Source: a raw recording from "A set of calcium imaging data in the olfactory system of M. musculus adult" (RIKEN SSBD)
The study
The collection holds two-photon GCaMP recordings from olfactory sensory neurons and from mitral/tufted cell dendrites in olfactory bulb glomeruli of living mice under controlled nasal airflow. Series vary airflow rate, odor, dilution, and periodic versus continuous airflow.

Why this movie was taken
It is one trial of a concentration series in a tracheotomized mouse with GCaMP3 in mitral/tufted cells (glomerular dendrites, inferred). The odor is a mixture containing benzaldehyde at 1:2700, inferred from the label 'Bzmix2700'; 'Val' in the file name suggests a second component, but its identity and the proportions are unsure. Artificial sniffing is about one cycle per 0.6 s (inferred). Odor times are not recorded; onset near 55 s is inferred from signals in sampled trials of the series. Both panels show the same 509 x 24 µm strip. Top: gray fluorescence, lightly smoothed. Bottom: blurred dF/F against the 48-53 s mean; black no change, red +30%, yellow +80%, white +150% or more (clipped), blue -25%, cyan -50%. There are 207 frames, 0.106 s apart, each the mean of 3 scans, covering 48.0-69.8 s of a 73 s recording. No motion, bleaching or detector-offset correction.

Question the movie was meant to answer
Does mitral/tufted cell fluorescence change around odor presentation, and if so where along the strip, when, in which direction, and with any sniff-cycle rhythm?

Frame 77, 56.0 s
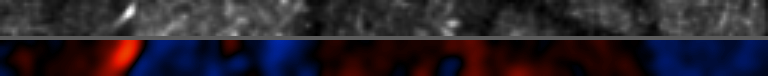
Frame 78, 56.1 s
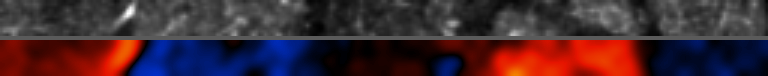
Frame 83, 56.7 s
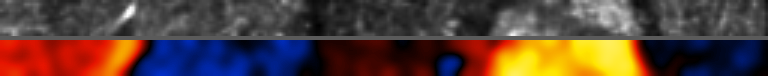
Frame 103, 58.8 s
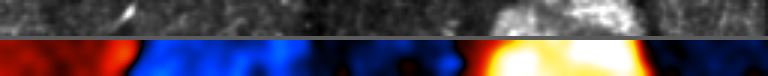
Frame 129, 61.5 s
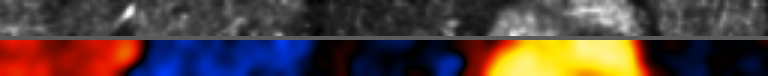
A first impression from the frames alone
One process is excited for about 6 s, then drops below its pre-odor level and stays there while its neighbours recover. Seen: the process is bright before odor, rises from about 55.9 s, stays roughly 30-60% up, collapses over about 1 s from 62 s, and remains about 20-25% below baseline until 69.8 s. The left-end tuft is then slightly positive and the adjacent dense zone is back near baseline with its fine structure. Known: mitral/tufted cells can be inhibited or fall silent after excitation. Inference: the process may belong to one tonically active cell (mitral, tufted or juxtaglomerular) whose resting brightness partly reports firing, and which is silenced after its burst. The sharp end contrasts with the slow fading of the strong zone, so the cause could be local inhibition, an afterhyperpolarization or loss of its own input.

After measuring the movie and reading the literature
One nerve-cell process dims after odor
In one trial in one mouse, one of 71 bright structures in a strip of olfactory bulb brightened for about six seconds, apparently during the odor, then dropped within a second well below its starting level and stayed low for at least seven seconds.

What could not be tested comes first: there are no repeat trials, no stimulus log, no reference dye and no readable source paper. The result is one process in one trial.

A bright process about 10 um long lies between a weakly responding tuft and a dense glomerular zone. Before odor its brightness swings with artificial sniffing by 8-10%, which suggests, but does not prove, ongoing airflow-driven firing. At 55.94 s it jumps to about +40%. From 62.21 s it falls with a time constant of 0.38 s to about -40% (about -60% after background subtraction), and it is still at -34% at the end. The reader's -20 to -25% was diluted by the display blur.

The event is selective within the strip. Of 71 bright structures, 24 rose by more than 20% during the odor and one of these ended below -12%; the other 70 ended between -9% and +107%. Nine others, in or beside the dense zone, were low at 63-66 s, but they were recovering from suppression during the odor and returned to within 5% of baseline.

Could processing or excerpting have made it? The two panels agree after calibration, so gamma, blur and black level alter its size but not its presence. Averaging three scans cannot create a 7 s step. The clip at 48 s matters: only 7.5 s of baseline exists, and the process was already sagging by 10% before odor, so its longer-term resting level is unknown. The recovery is also cut off at 69.8 s.

Could it be focus? Lateral shifts are at most 0.13 um and flanking structure is unchanged. In-plane blur is excluded. A small axial movement of this process alone is not: it could dim without broadening. I first took loss of sniff rhythm as evidence for silencing. It falls from about 9% to 1.6% of resting brightness, but relative to the process's own background-subtracted brightness it is 14% before, 7% after the fall and 12% at the end. Most of the loss follows the dimming, so this argument is withdrawn, and complete silence is not shown.

A real fall in activity remains most likely (0.8), because the fall is fast, recovers slowly, is selective and coincides with changes elsewhere near 62 s. Its cause is untested: slow afterhyperpolarization, inhibition at odor offset, lost input and a spontaneous switch all remain.

The nearest paper opened shows rat mitral cells alternating between respiration-locked bursts and long silences, with a proposed slow influence after bursts, but no odor-evoked excitation-inhibition sequence in mitral cells. Slow afterhyperpolarization ends such bursts in slices, and suppression below baseline is published. What is left as new is one calcium example of excitation followed by a lasting undershoot, too little to claim a new phenomenon.

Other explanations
1. Local axial shift of this process out of focus (0.10). For: no reference channel; a thin process leaving a two-photon plane can dim without broadening, and rhythm falling roughly with brightness fits. Against: flanking structure unchanged within tens of micrometers, no lateral shift, and the fall coincides with changes elsewhere at 62 s.
2. Bleaching or photodamage (0.03). Against: falls in 1 s after seconds of plateau and then slowly recovers; 70 other structures do not do it.
3. Display, black level, or bleed from the dense zone (0.03). Against: present on both panels, after offset calibration and background subtraction, and after the dense zone recovered.
Within genuine activity change:
4. Slow afterhyperpolarization or activity-dependent burst termination (0.45). For: only this structure undershoots; slow AHP ends mitral bursts in slices; long refractory silence follows mitral bursts in vivo. Against: those in vivo bursts last about 120 s, odor excitation often starts them, and no excitation-inhibition sequences were seen in mitral cells.
5. Recurrent or lateral inhibition unmasked at offset (0.25). For: the strong zone stays high and the right zone rises briefly from 62 s. Against: the adjacent dense zone is being released from suppression then.
6. Loss of own excitatory drive (0.15). For: mitral/tufted suppression usually matches reduced glutamate. Against: the neighbouring tuft stays above baseline and rhythmic, though its sniff phase differs from the process by about 55 degrees, so it may not share the glomerulus.
7. Spontaneous state switch (0.15). For: sag from 52.5 s; spontaneous mitral silences are published. Against: start and end coincide with stimulus-linked changes. One trial cannot exclude it.

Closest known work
Nearest: PMC4254087 (opened), rat mitral cells in vivo. Same: respiration-entrained spontaneous firing, long silences, asynchrony between neighbours, a proposed slow hyperpolarizing influence after bursts. Differs: spikes, rats, bursts of about 120 s, simple excitation or inhibition to odor, no sequences in mitral cells. Left as new: one calcium example of excitation followed by a 7 s undershoot in one process.
PMC8982644 (opened): slow afterhyperpolarization ends mitral bursts; slices, no odor.
PMC8059884 (opened): suppressive and biphasic signals, biphasic in 3.5% of glomerulus-odor pairs for glutamate; glomerular, with suppression scored to 0.5 s after odor.
PMC6397952 (opened): mitral/tufted responses to concentration decrements that do not recover on the next sniff; spikes, a few sniffs.
PMC6597857 (opened): sparse inhalation-linked suppression, detectable depending on baseline activity.
PMC3578271 (opened): juxtaglomerular ON, OFF and INHIBITED cells; no undershoot after excitation in the passages read.
PMC5890244 (opened): heterogeneous sister mitral/tufted cells.
PMC13116878 (opened): basal glomerular activity allows graded decreases.
PMC5719977, PMC8275716, PMC4672005 (opened): no match in the passages read.

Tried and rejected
Gray values without black level gave -55%, inflated; replaced after offset fitting.
A registration call failed and was redone.
Disproportionate loss of sniff rhythm as proof of silencing: rejected, because normalization to current brightness removes most of it.
Shape preservation as proof of focus: limited. In-plane blur is excluded, an axial exit of a thin process is not.
Sniff phases in a check used floating frequencies and are discarded; a check uses one fixed frequency.
Fast correlations with other regions changed sign between epochs and were not used.
A search for a second structure with a late undershoot found 0 of 70; the same search finds the known process.

